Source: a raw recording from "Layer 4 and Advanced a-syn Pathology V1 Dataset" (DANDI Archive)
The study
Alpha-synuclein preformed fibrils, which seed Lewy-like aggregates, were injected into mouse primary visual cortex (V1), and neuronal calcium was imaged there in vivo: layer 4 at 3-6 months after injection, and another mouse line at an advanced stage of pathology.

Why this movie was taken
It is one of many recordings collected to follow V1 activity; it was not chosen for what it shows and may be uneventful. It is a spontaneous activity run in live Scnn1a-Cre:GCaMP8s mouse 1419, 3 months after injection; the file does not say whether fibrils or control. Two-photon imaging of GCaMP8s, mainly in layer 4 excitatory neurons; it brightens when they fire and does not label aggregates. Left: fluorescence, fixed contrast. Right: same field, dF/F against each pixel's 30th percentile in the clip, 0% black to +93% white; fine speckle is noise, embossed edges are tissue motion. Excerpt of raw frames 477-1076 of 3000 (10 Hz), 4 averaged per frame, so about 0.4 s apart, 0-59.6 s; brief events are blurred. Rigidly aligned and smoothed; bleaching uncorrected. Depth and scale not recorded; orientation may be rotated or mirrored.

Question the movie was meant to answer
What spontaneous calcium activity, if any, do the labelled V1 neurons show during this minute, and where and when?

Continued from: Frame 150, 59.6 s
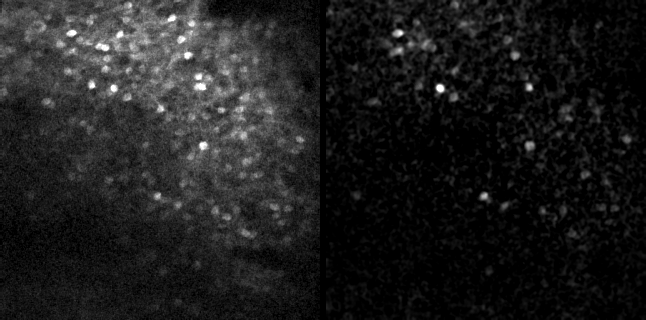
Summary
Layer 4 excitatory neurons combine thalamic drive, mutual excitation and local inhibition, so they can fire without an imposed stimulus. Spiking admits calcium, GCaMP8s brightens, and the signal fades once spiking slows. About a dozen somata were already active at 0 s, several of them for 5-8 s. Firing then passed among small, changing groups: the far arm (8.0-9.6 s), dense-band neurons (12.4-20 s), the middle and outer band (24-27 s), a tight far-arm cluster (30.4-30.8 s), the far arm again (52.8-53.6 s) and the dense band (56.8-59.6 s). Individual neurons ranged from brief bursts to bouts of seconds. An outer-band cell jumped to the top of the dF/F range at 31.2-32.0 s. One near the dark notch, already strong at 0-5 s, reached the top again at 34.8-36.8 s and stayed raised to 43.2 s. Diffuse rises, such as at 15.6 and 26.4 s, mix possible neuropil activity with tissue movement. Around 32.8 s the whole field, including sparsely labelled tissue, dimmed by about a tenth, so neuropil silence alone is unlikely. No clear network-wide burst or travelling wave appeared.

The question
The movie answers this partly. Layer 4 neurons show sparse, mostly asynchronous activity throughout the minute, concentrated in the curved band and changing membership within seconds. Of 145 sites that became active, 2-19 were up at any moment (median 8-9). That maximum is no higher than in time-shuffled traces, although the number varied slightly more than chance, so some slow shared modulation or movement is possible. Neighbours resembled each other slightly more than distant cells, but not once local background was removed, so local shared drive is not shown. Separate somata at 0.0, 26.8, 43.2 and 59.6 s show real firing most clearly. Weak onsets during movement, as at 15.6 and 24.0-25.6 s, remain uncertain. Averaging to 0.4 s hides spike order and brief events, and the clip-based baseline can understate persistent firing. Behavioural state is unknown. Fibril seeding raised spontaneous activity and synchrony in somatosensory layer 2/3 (PMC8643497), but without treatment identity, an aggregate label or controls, this activity cannot be called normal or altered.

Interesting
1. Two adjacent dense-band somata, a mid-band cell and an outer-margin cell are active at 12-20 s and again at 54-59.6 s, a larger overlap than in time-shuffled traces. The cells and windows were picked after viewing, and in another minute from the same field these cells were mostly not active together. Confidence in a recurring ensemble is low. Test it in all 3000 raw frames with motion-corrected, neuropil-subtracted traces.

2. An inner-edge soma brightens with a thin process joined to it (15.6, 30.8-31.2, 35.2, 37.6-39.2 s). The two rise and fall together above local background here (r = 0.85) and more weakly in another recording of the same field (r = 0.51). Confidence is high that the process is this neuron's, low on mechanism; spikes invading a dendrite would fit. A z-stack with a structural marker, then fast soma-dendrite imaging, would test it.

3. Some neurons stay raised for many seconds, such as the one near the notch from 33.6 to 43.2 s. This sensor's signal half-decays in about 0.14 s (median) after visual responses in mouse V1 (PMC10060165). Confidence is high that the signal persists, moderate that continued spiking rather than slow calcium clearance causes it. Targeted electrical recording with imaging would separate these; comparing fibril and control mice with aggregates labelled could test a link to pathology.

